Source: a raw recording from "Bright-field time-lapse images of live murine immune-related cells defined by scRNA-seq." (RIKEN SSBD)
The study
The depositors filmed single live mouse cells in bright field, then isolated each with an automated cell picker and profiled it by single-cell RNA sequencing, which gave the cell its type. One set covers three cell lines (T cell, leukemia, hematopoietic progenitor); the other covers primary blood CD4+ T, CD8+ T and B cells.

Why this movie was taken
It is one of many recordings in a collection linking label-free images to sequencing-defined types, and was not chosen for any event. This cell was typed as the hematopoietic progenitor line; the three lines were apparently imaged as a mixture (inferred from the file name). Greyscale transmitted light, Nikon Ti2-E, 20x objective, one focal plane; brightness is optical contrast and depends on focus, not a reporter. 30 frames, 1 min apart, 0 to 29 min. The field is a 32 x 32 µm crop, enlarged 4x to 0.08 µm per pixel, with fixed contrast and no frames dropped or averaged. The crop appears re-centred on the cell (inferred), so travel cannot be read and neighbours or debris may shift. Any other cell is of unknown type. No treatment or stimulus is recorded; medium, temperature and substrate are unknown.

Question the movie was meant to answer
No specific question is stated for this movie; what do the cell's outline, shape and internal texture look like over 29 min, and do they change?

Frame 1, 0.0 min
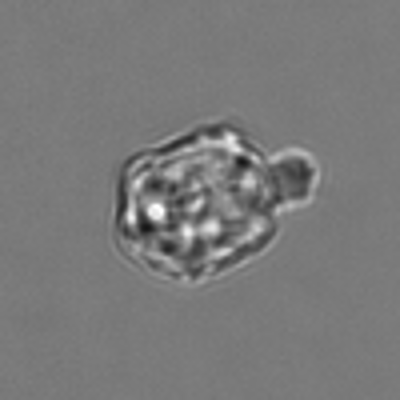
This is a single mouse hematopoietic progenitor-line cell, a non-adherent blood precursor whose shape is set mainly by its actomyosin cortex, a thin contractile actin layer under the membrane. In such cells generally, cortical tension tends to round the body, while local actin polymerisation pushes out pseudopods, and local weakening or detachment of the cortex lets cytoplasmic pressure inflate blebs. The nucleus usually fills much of the cell, with mitochondria, vesicles and granules packed around it. With no label or recorded stimulus, the recording tests what this sequencing-typed cell does spontaneously over 29 min: whether it holds its outline, remodels it, or rearranges its contents.

At the start the cell is intact but not at rest as a simple sphere. The body is about 11–13 µm across with a faceted outline, suggesting uneven cortical tension or weak spreading. From one side it extends a smooth, rounded lobe about 4 µm wide, joined without a clear neck and lacking the coarse granules that fill the body. Organelle exclusion fits a bleb or a blunt actin-filled pseudopod; a uropod or an attached fragment is less likely but possible. The lobe's edge contrast is reversed relative to the body's rim, so the two probably lie at different heights, and some of the lobe's smoothness may be focus. The refractile spots inside are probably vesicles or lipid droplets, and no nuclear boundary can be assigned confidently. Whether the lobe retracts within a minute or two, or persists, will help separate these readings.

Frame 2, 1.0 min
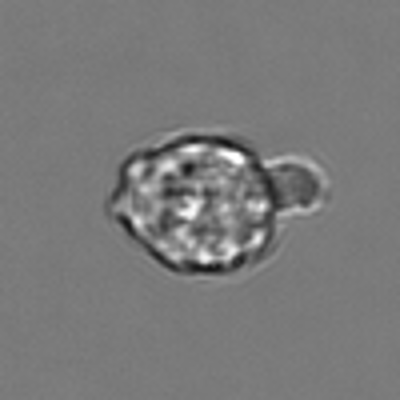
The progenitor remodels its cortex within a minute. The many-cornered body becomes smoother, especially beside the lobe, and its opposite end tapers to a small point, while its overall proportions stay near 11 by 13.5 µm. Cortical tension is therefore evening out the facets without squeezing the body as a whole, and the point could be a small protrusion or a tether to the substrate. A roll of the cell or a focus shift could account for part of the smoothing and the sharper rim.

The lobe has not retracted; it still reaches about 4–5 µm from the body and remains free of coarse granules. The body's rim now runs distinctly across its base. That fits a bleb whose membrane has lifted off a cortex left behind, which would hold organelles back, but an overlapping or attached fragment would look similar. One minute of persistence does not exclude a bleb or a pseudopod.

The refractile organelles have a new arrangement, and the brightest earlier spot can no longer be identified, so they moved, turned with the cell or left focus.

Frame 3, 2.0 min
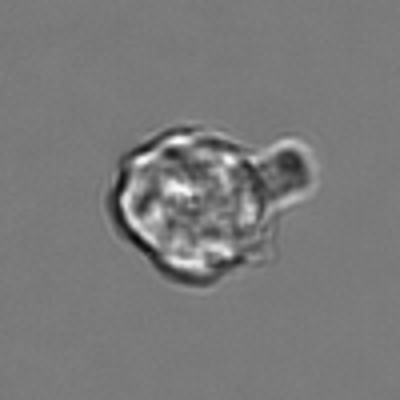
The progenitor is now remodelling both ends and appears to be building a second protrusion. The small point opposite the lobe has been absorbed into a smooth edge, while the body stays about 12–13 µm across, so this is local reshaping rather than overall contraction. Beside the lobe's base, a very thin, faint sheet extends about 2–3 µm beyond the granular body. Its low contrast and lack of organelles fit an actin-rich lamella or ruffle, though a shallow bleb is possible.

The lobe changes from a rounded knob into a blunter, straighter-sided finger at a new angle, with a dark patch near its tip that could be contents or thickness. Blebs in other cells typically retract over 1–2 min (PMC4632591), so its persistence and reshaping make a simple transient bleb less likely and a pseudopod or uropod more plausible. Its flanks now flare into the body, weakening the attached-fragment reading, although the dark boundary across its base remains. The refractile organelles have rearranged again, through movement, cell rotation or focus.

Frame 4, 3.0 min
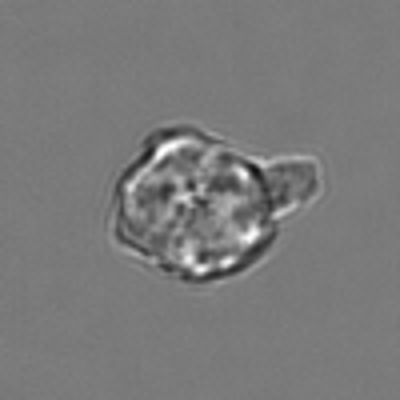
The progenitor is moving its protrusive activity around its edge while keeping one dominant lobe. The thin sheet beside the lobe's base has gone, leaving a compact, dark-edged corner, so the second protrusion suggested earlier was not sustained. Retraction or folding back within a minute fits a ruffle, though a shallow bleb could also be reabsorbed this fast. About a quarter-turn from the lobe, a smooth, granule-free cap about 1 µm high now bulges outside the bright rim, and a faint narrow fringe borders the corner opposite the lobe. These could be small blebs or new ruffles, or the same edge features brought into view by cell rotation.

The lobe stays about 4–5 µm long and holds nearly the same place on the body, but becomes more wedge-shaped with an angular tip, and loses its dark tip patch. Its weaker contrast suggests thinning, although focus may contribute. An angular, flatter shape fits an actin-supported pseudopod better than a pressure-inflated bleb. The body remains about 12 µm across, so this is local cortical remodelling rather than overall swelling or contraction.

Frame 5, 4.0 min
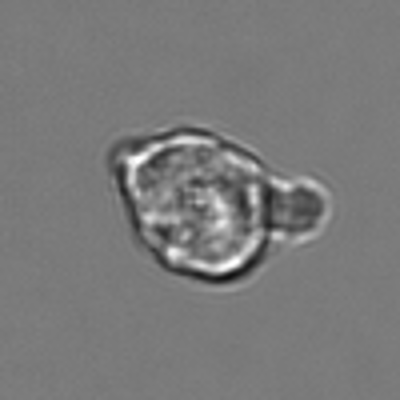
The progenitor's main lobe rounds up again while activity at the opposite edge shifts position. The angular wedge becomes a smooth knob with a slight waist, still about 5 µm long and free of coarse granules, and its place on the body shifts about 20° further round than any it has held so far. Rounding within a minute suggests that membrane tension and internal pressure now shape the tip more than actin pushing does. This weakens my 3-minute preference for a flat pseudopod: a long-lived bleb, or a protrusion alternating between the two modes, fits as well. The dark boundary at the base is now straighter and sharper, consistent with a contractile neck or retained cortex, though cell rotation or an overlapping fragment could also produce it.

Across the body, the shallow cap has flattened, and a granule-free bump about 1 µm high now sits at the nearby corner. The bulge may have travelled along the cortex, or one regressed as another formed. The body stays about 12 µm across; its more continuous rim could be smoother cortex or a focus change.

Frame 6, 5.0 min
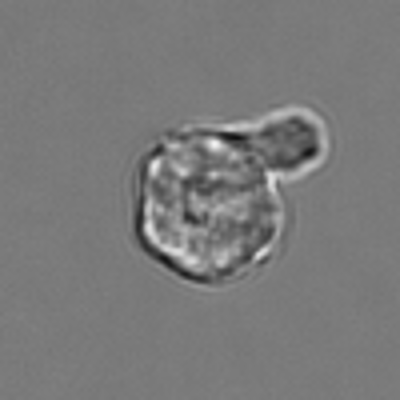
The progenitor keeps its main protrusion but reorients it, now by about 40° around the body in a minute. The lobe remains about 5 µm long, granule-poor and blunt, and its outer flank now runs almost tangentially into the body's edge. Either the cell rolled or pivoted, carrying the lobe with it, or cortical flow shifted its base. The organelle pattern has changed too, but it has done so every minute, even when the lobe held its place, so it does not favour turning over cortical flow.

The straight dark boundary across the base has faded, and the body's cytoplasm appears to grade into the lobe. This weakens the attached-fragment reading and the idea of a fixed contractile neck or retained cortex, although a new viewing angle or focus could hide such a boundary. A long-lived pseudopod or uropod now fits somewhat better than a single bleb. The small opposite bump is gone, so it probably regressed or turned out of view. The body is rounder but still about 12 µm across, without obvious overall swelling.

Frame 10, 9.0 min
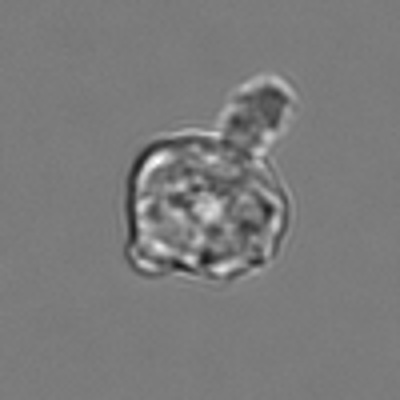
The progenitor keeps its long-lived protrusion and repeatedly reshapes it, while the opposite edge becomes active again. The dark boundary across the lobe's base returns at 6 min. By 7 min the lobe is pinched into a round knob on a short neck, with the body tapering into it. The waist is gone at 8 min, and by 9 min the lobe is a finger about 6–7 µm long at a steeper angle. A transient actomyosin constriction could explain this, though tilting could mimic part of it. The base boundary comes and goes, so it is poor evidence for a fixed neck. Nine minutes of persistence favours a pseudopod or uropod over a single bleb.

Opposite the lobe, the edge becomes ragged at 7 min, suggesting ruffling; a small bump follows at 8 min and a broader rounded one at 9 min. A smooth outer contour also stands about 1 µm outside an angular inner line along one flank, as in a shallow bleb, although an overlapping fold is possible. The body remains about 12 µm across.

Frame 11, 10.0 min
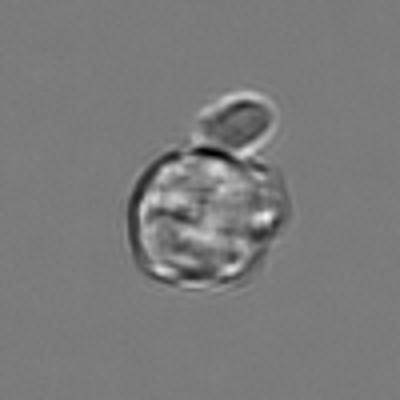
The progenitor shortens and rounds its main protrusion while the opposite edge calms. The 6–7 µm finger becomes a smooth oval reaching about 4.5 µm beyond the body, leaning obliquely over its base, with more uniform, granule-free contents. Membrane tension with partial retraction of the actin support could produce this, although folding or tilting could also shorten its apparent reach. The body's rim now forms a strong dark arc across the base, so a constricted neck, an overlapping lobe and an attached fragment all remain possible; persistence alone cannot exclude the last.

The ragged, bumpy edge opposite is now a smooth curve, consistent with reabsorbed blebs or ruffles and more even cortical tension, or with the cell having turned. On the flank beside the lobe, the sharp outer contour gives way to a faint, granule-poor wedge, perhaps a thin lamella or the earlier shallow bleb changing shape. The body remains roughly 11–13 µm across, without clear swelling.

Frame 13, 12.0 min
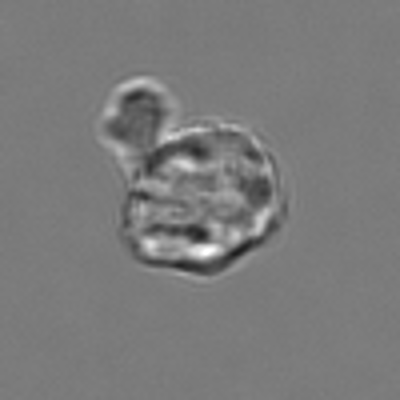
The progenitor's lobe looks more like a true extension of the cell than a stuck-on fragment. At 11 min the body's flank tapers continuously into it, giving a neck-like stalk that carries the tip about 5–6 µm out. The fainter, finer contrast suggests that frame lies nearer focus, so the strong base arc at 10 min was probably partly optical or from overlap.

The lobe then swings around the body, slowly at first and faster in the second minute, about 55–60° in all. It ends as a broader, notched knob, with a thin tapering skirt joining one flank. Cortical flow could drag its base, or the whole cell could pivot; the reorganised granules do not separate these. An uneven tip fits local actin pushing better than uniform inflation.

A granule-free bulge on another flank at 11 min is gone by 12 min, as for a brief bleb or ruffle. The edge opposite the lobe becomes angular again, so the calm at 10 min was short-lived.

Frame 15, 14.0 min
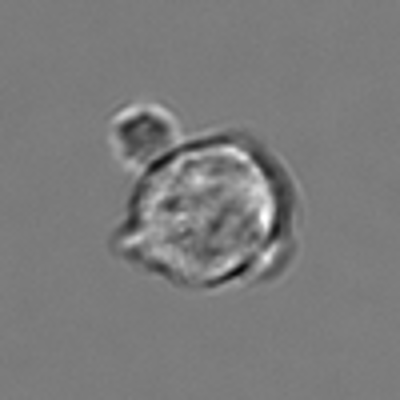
The progenitor reels in part of its main lobe and starts new protrusions elsewhere. By 13 min the notched knob has shrunk to a compact bud with a core about 3 µm wide, and the thin skirt is gone; it widens slightly by 14 min. Loss of actin support or drainage of cytoplasm into the body could do this, though tilting could contribute. The lobe's angle barely changes, so the rapid swing has paused.

Roughly opposite, a tiny point appears at 13 min and a broader, shallow knob occupies that region at 14 min. A second pointed protrusion, about 1.5 µm long, has emerged on another flank. Their simultaneous presence suggests several local sites of actin pushing or cortical weakness rather than one stable front.

The main body is rounder, still about 12 µm across, and a smooth crescent now borders its granular interior, perhaps organelle-free cortex or a shallow bleb, though defocus can thicken a rim. That rim again crosses the lobe's base, so my 12-minute preference for true continuity remains unproven.

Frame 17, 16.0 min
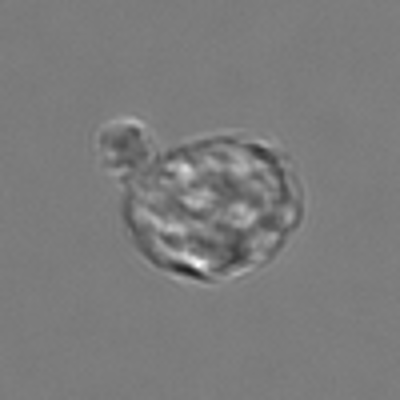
The progenitor reshapes its main lobe from bud to broad finger to knob at almost constant reach, while its side protrusions subside. By 15 min the compact bud has become a finger whose outer flank merges with the body, and by 16 min it is a rounded head about 4 µm wide on a tapering base. The tip stays about 5 µm beyond the body throughout, so the change is mainly in how wide and how open the base is. Cytoplasm filling and then leaving the base, with membrane tension rounding the tip, could explain this, as could tilting. The dark arc across the base has largely gone in these finer-textured, probably better-focused views. That again favours a true extension of the cell and suggests the 14-minute arc was partly defocus.

The opposite knob is gone by 15 min and the pointed protrusion has sunk to a low corner, which is lost by 16 min, so neither became a stable front. The edge is irregular at 15 min, but smoother at 16 min, when a shallow cap about 1 µm high lies outside the rim opposite the lobe, probably a low bleb or fold. The body becomes oval, roughly 14 by 11.5 µm, consistent with uneven cortical tension or a turn rather than swelling.

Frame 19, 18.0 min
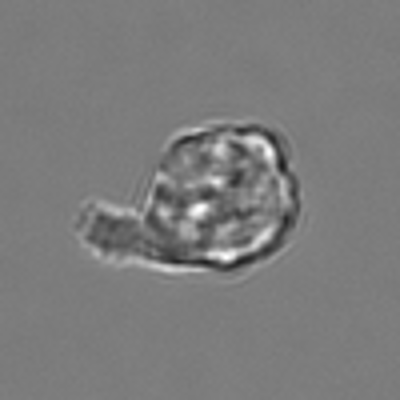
The progenitor re-extends its main lobe and sweeps it around the body, changing the knob into a broad, granule-poor finger. Most of the swing, about 40° of roughly 50°, comes in the first minute as the finger reaches about 6–7 µm. It then narrows and shortens slightly, ending with a blunt, squared tip. Cytoplasm pushed into the lobe, with actin supporting its shape, could explain this, though tilting may alter its apparent length.

By 18 min, the lobe's outer edge runs smoothly into the body's flank, with no complete boundary across its base. This strengthens the case for a true extension, probably a pseudopod or uropod, over an attached fragment.

Opposite the lobe, the shallow cap becomes a pointed corner and then a low bump in much the same region. If these are one structure, the lobe's base moved relative to the body, favouring cortical flow over rigid rotation. The body turns briefly triangular, with fine, ragged edges suggesting ruffles, then rounds to about 12 µm; its heavier rim may be focus.

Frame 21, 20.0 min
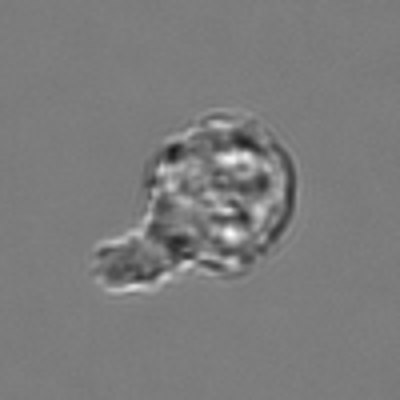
The progenitor's main lobe briefly becomes a smooth, tapering extension of the body, then forms a broader, uneven-edged knob at a new angle. At 19 min, body and lobe together make a teardrop about 18 µm long. Body-like texture reaches into the lobe's base and no boundary crosses it, further supporting a true extension through which cytoplasm can probably pass. The tip's contrast also reverses for this one frame, turning from a dark core with a bright rim to a bright core with a dark rim, so the tip probably tilted through the focal plane and back. By 20 min a cleft separates one flank of the lobe from the body, and its head is about 4 µm wide with wavy edges. Renewed constriction near the base and patchy actin pushing at the edge could produce this, although tilting and focus also alter the view.

The lobe barely changes direction in the first minute, then swings roughly 25–30° in the second, so its reorientation still comes in bursts. A bump about 1 µm high on the far side at 19 min is gone by 20 min, when a shallow, granule-free cap stands on another flank, consistent with short-lived blebs or ruffles. The body stays about 12–13 µm across, without clear swelling.

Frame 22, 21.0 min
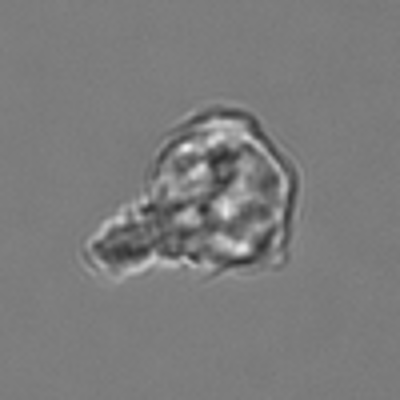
The progenitor broadens the root of its main lobe and draws the body into it, undoing the constriction suggested at 20 min. The cleft beside the lobe is gone, and the base is now about 5–6 µm wide. Mottled, body-like texture runs into it without a crossing boundary, again supporting a true extension. Relaxation of a contractile neck, letting cytoplasm into the base, would fit, though tilting could also hide the cleft. The lobe swings back by roughly 10–15°, so its turning around the body is not steadily one-way.

Fine serrations line both flanks near the base, probably small ruffles or membrane folds as the surface is rearranged. On the opposite side, the shallow cap gives way to a longer, smooth, granule-poor rim about 1 µm deep, ending in a small corner. This could be a broad low bleb or thin lamella, although focus can exaggerate a double contour. Body and lobe together still span about 17–18 µm, pointing to redistribution rather than clear swelling.

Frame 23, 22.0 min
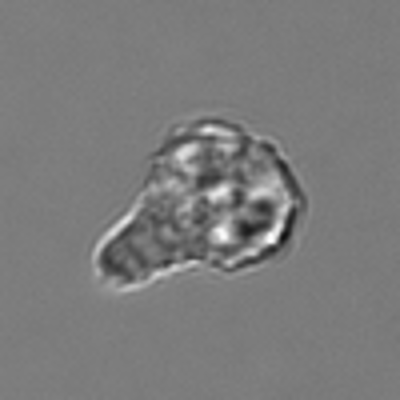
The progenitor opens its main lobe more widely into the body and smooths its sides, continuing the relaxation of the base seen at 21 min. The root is now about 7 µm across, tapering to a blunt tip roughly 4 µm wide. The fine serrations have mostly given way to smooth flanks, so those ruffles or folds were short-lived. Cytoplasm filling the base and pulling slack membrane taut could do this, though focus may sharpen the edges. Finely mottled contents run from body to lobe without a boundary, while the coarsest, most refractile organelles stay in the body, as if the lobe admits cytoplasm but few large organelles. The lobe's direction barely changes.

Opposite, the long granule-poor rim has resolved into a discrete lens-shaped cap, about 5 µm wide and 1 µm high, over a dark inner line. That favours a shallow bleb over a thin lamella there, though an overlapping fold remains possible. The small corner has gone, and a faint point marks another part of the edge. Overall length remains about 17–18 µm.

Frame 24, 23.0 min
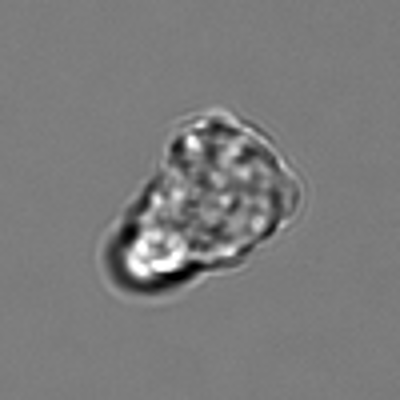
The progenitor's finger-like lobe rounds and broadens at its end without pulling back. The blunt tip becomes a highly refractile, ring-like dome about 5 µm wide with a heavy dark border, while the body turns finer-textured. The lobe's contrast has reversed, from a dark core with a bright rim to a bright core with a dark rim, and the body's has not. A uniform focus shift would not readily do that, so the end has most likely moved to a different height, as a tilting lobe would. The exceptional strength of the contrast suggests that it also thickened, with cortical tension rounding the tip as cytoplasm piled up there.

The broad root stays open and no new neck appears, so the end still looks continuous with the body. Small refractile spots now lie near that root. The bright ring could be organelles entering the lobe or light focused by its curved surface, so it does not overturn their apparent exclusion.

Opposite, the lens-shaped cap is gone, consistent with bleb reabsorption or turning out of view, and a granule-poor bulge about 1 µm deep appears on a neighbouring flank. Overall length is still about 17 µm, so shape is again redistributed without obvious swelling.

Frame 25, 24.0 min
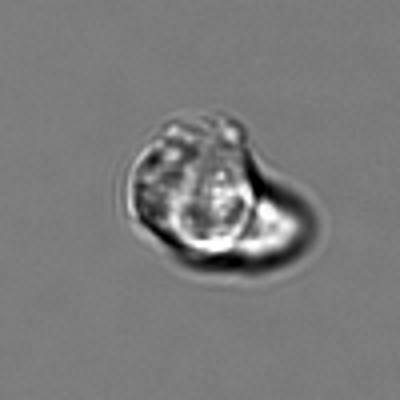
The progenitor abruptly changes axis. The rounded end present at 23 min is gone from its old site, and a lobe about 5 µm long now projects roughly 110° around the body, the largest one-minute shift so far. The whole cell may have rolled or pivoted, carrying one lobe with it. Alternatively, cytoplasm drained from the old end into a new lobe near the shallow bulge seen at 23 min on that side. One-minute sampling cannot separate these, so the lobe's identity is no longer secure.

The new lobe is again strongly refractile, and its heavy dark border continues along the adjoining body edge, so this side of the cell is probably thick or raised. A curved inner contour about 6 µm across now separates body from lobe, ending the open root seen at 21–23 min. Retained cortex, a fold or overlap could produce it; calling it a nucleus would be a guess.

Away from the lobe, the edge is uneven and carries a small knob, probably a bleb or ruffle. Overall length falls to about 15 µm, consistent with rounding or tilting.

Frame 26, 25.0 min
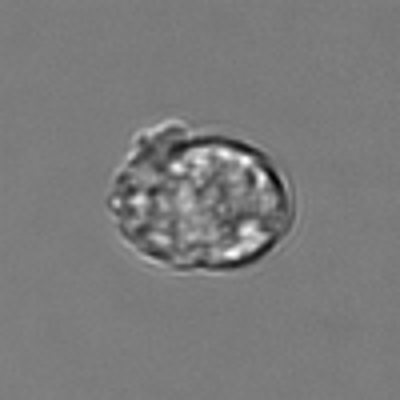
The progenitor loses its distinct lobe for the first time in the recording and becomes a compact oval, about 14.5 by 10.5 µm. The lobe's cytoplasm may have drained back into the body as its support was lost and cortical tension smoothed that side. A lobe tilted above or beneath the body could also disappear, and size cannot decide: so small a lobe would widen a 12 µm body by only a few percent on merging. If it did merge, the attached-fragment reading becomes very unlikely.

The curved inner contour has gone with the lobe, so it was probably a transient fold, neck or overlap rather than a fixed compartment. The heavy, refractile border has thinned, consistent with a flatter cell or a focus change.

The cell now has two contrasting ends: one smooth and rounded, the other ragged, with a granule-poor fringe about 5 µm wide on one shoulder and a tiny knob nearby. The fringe resembles actin-driven ruffles, though clustered small blebs are possible. Whether this becomes a stable front is not yet clear.

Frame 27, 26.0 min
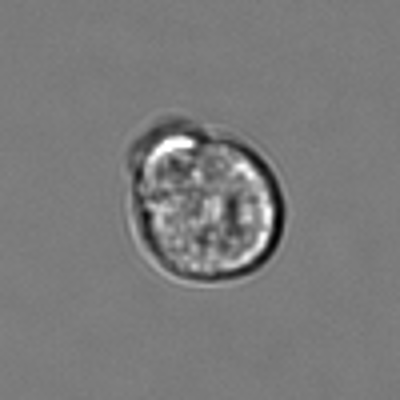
The progenitor pulls in its elongated axis and rounds up, so the ragged end seen at 25 min has not become an advancing front. The main body goes from a 14.5 by 10.5 µm oval to about 12 µm across, with a heavier, more continuous rim. More even cortical tension would round and thicken the cell this way, although a focus shift or turning could add to the darker rim.

On the same shoulder, the uneven fringe is replaced by a smoother, faint, granule-poor cap about 6 µm wide and 1.5–2 µm high, and the tiny knob is gone. Rising pressure could have inflated the ruffled membrane into a shallow bleb, but a folded-back lamella is also possible. Beneath it, an intensely refractile arc and a notch mark a rounded shoulder, perhaps a curved surface focusing light or a short lobe overlapping the body. That overlap keeps the lobe's merger at 25 min unproven, though no finger has re-emerged.

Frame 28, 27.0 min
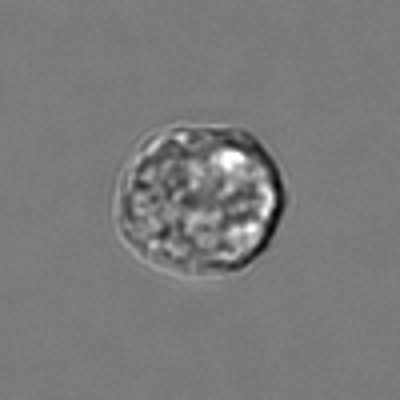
The progenitor takes in the shallow cap and becomes a single compact body, with no lobe, notch or finger. The cap, the refractile arc beneath it and the notch have all gone, and the body measures about 13 by 12 µm. Cytoplasm from the cap and shoulder probably flowed back as the cortex reformed or pulled the membrane in. This is the third frame without a finger, as expected if the lobe merged at 25 min, but the outline is no larger than the body alone was while it carried the lobe, so a short lobe lying over or under the body could equally be hidden.

The cortex is not uniform. One half keeps a thick, dark rim, while the other has a thin, faint, slightly faceted edge, suggesting that side is thinner or flatter, or that the cell is tilted. A granule-poor strip about 1 µm deep along one flattened edge may be a remnant of a bleb or ruffle. The organelle texture has coarsened and rearranged, and a refractile patch about 2 µm wide near that strip could be clustered vesicles, a fold focusing light, or a lobe seen end-on.

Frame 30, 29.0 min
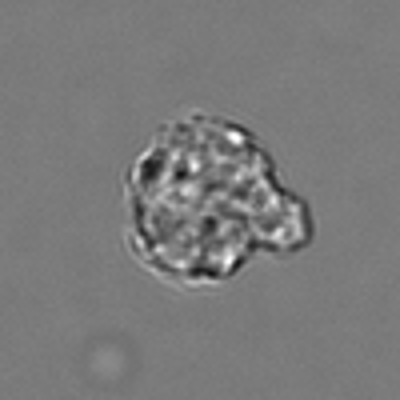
The progenitor shows a prominent lobe again, ending its compact phase. At 28 min the body is still roundish, but shallow granule-poor caps about 1 µm high line part of its edge, and the refractile patch has grown to about 3 µm beneath a very thick rim. By 29 min that rim has thinned and the patch is a small spot, while a blunt lobe 3–4 µm long and about 4 µm wide projects from another part of the edge, at least 60° around from the patch. It stands within a few degrees of where the lobe stood at 24 min. Local cortical weakening with cytoplasmic inflow, then actin support, could build it within a minute. The old lobe could instead have pointed along the viewing axis and swung back into view, but the patch does not mark the spot where it emerged.

Mottled, body-like contents fill the lobe without a boundary at its base, supporting a true extension and weakening the idea that it excludes organelles. Unlike the lobe of the first 22 min, this one shares the body's dark-edged contrast, so it probably lies at a more similar height and its contents are easier to compare. Over 29 min, the cell repeatedly remodels its outline and internal texture without clear swelling or a lasting front.

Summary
The cell is a non-adherent progenitor whose outline probably reflects a balance between cortical actomyosin tension, cytoplasmic pressure and local actin pushing. No label shows these forces directly.

For the first 23 min, one prominent lobe reached roughly 4–7 µm from a body about 12 µm across, alternating between knob and finger (0, 5, 9, 16 and 18 min). It reoriented in bursts, with smaller back-swings, and its base narrowed and reopened, most widely at 21–22 min. Elsewhere, small caps, points and ragged fringes came and went within a minute or two, consistent with blebs and ruffles.

The lobe's edge contrast was opposite to the body's for almost all of the first 22 min, so it probably lay at a different height. That contrast reversed briefly at 19 min and again at 23 min, when the end became rounded and strongly refractile, which points to tilting. A lobe then appeared about 110° away at 24 min, so its identity was lost. No distinct lobe was visible at 25–28 min, and one projected again at 29 min, close to its 24-minute position. Whether it regrew or swung back into view remains open. No protrusion became a lasting front.

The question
The movie answers the question partly. It clearly shows that outline and shape change at most one-minute steps while the body stays near 11–14 µm, without obvious swelling. A roundish body carries a lobe for most of the recording (0, 5 and 16 min), becomes club-shaped by 23 min, is a lobe-free oval at 25 min and compact at 26–28 min, and has a broad-based lobe at 29 min.

Internal texture is coarsest at 0–1 min, finest at about 12–15 min and coarser again from 19 min, but single organelles cannot be followed. Rotation, tilt and focus may cause much of that change. The movie does not establish mechanism or migration. Two of three other progenitor-line recordings in the set also show a single lobe that changes position, while the third stays nearly round, so such lobes are not unique to this cell, but how typical they are is unknown.

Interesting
1. The lobe's position advanced around the body by roughly 210° in one net rotational sense from 0 to 23 min, despite back-swings of about 5–20° (4, 8, 19 and 21 min). This could be whole-cell rolling or cortical flow carrying a uropod-like structure. The organelle pattern changes too much each minute to show whether the contents turned with it. I am fairly sure of the net shift before 24 min, but not of its cause. Fast volumetric imaging of nuclear, membrane and actin markers would separate them.

2. The lobe looked granule-poor for most of 0–18 min but was mottled and open to the body at 29 min. Its neck may act as an adjustable gate for organelles, but the early lobe lay at a different focus from the body, and near focus (11–12 min) lobe and body were similarly fine-textured; these could also be different lobes. My confidence is low. Mitochondrial and myosin labels, photobleaching across the neck and myosin inhibition would test this.

3. Short-lived caps or bumps tended to lie on the half of the cell away from the lobe (for example 4, 8, 9 and 19 min), though not always directly opposite, and others formed beside it (2 and 14 min). In other work, polarised CD34+ progenitors carry a rear uropod while actin marks the leading edge (PMC2794375), so this may be a weak front-to-rear axis; pressure coupling or chance could also explain it. The bias is modest, and bumps near the lobe are harder to see. Measuring protrusion angles in many cells, with and without myosin or Arp2/3 inhibitors, would help.

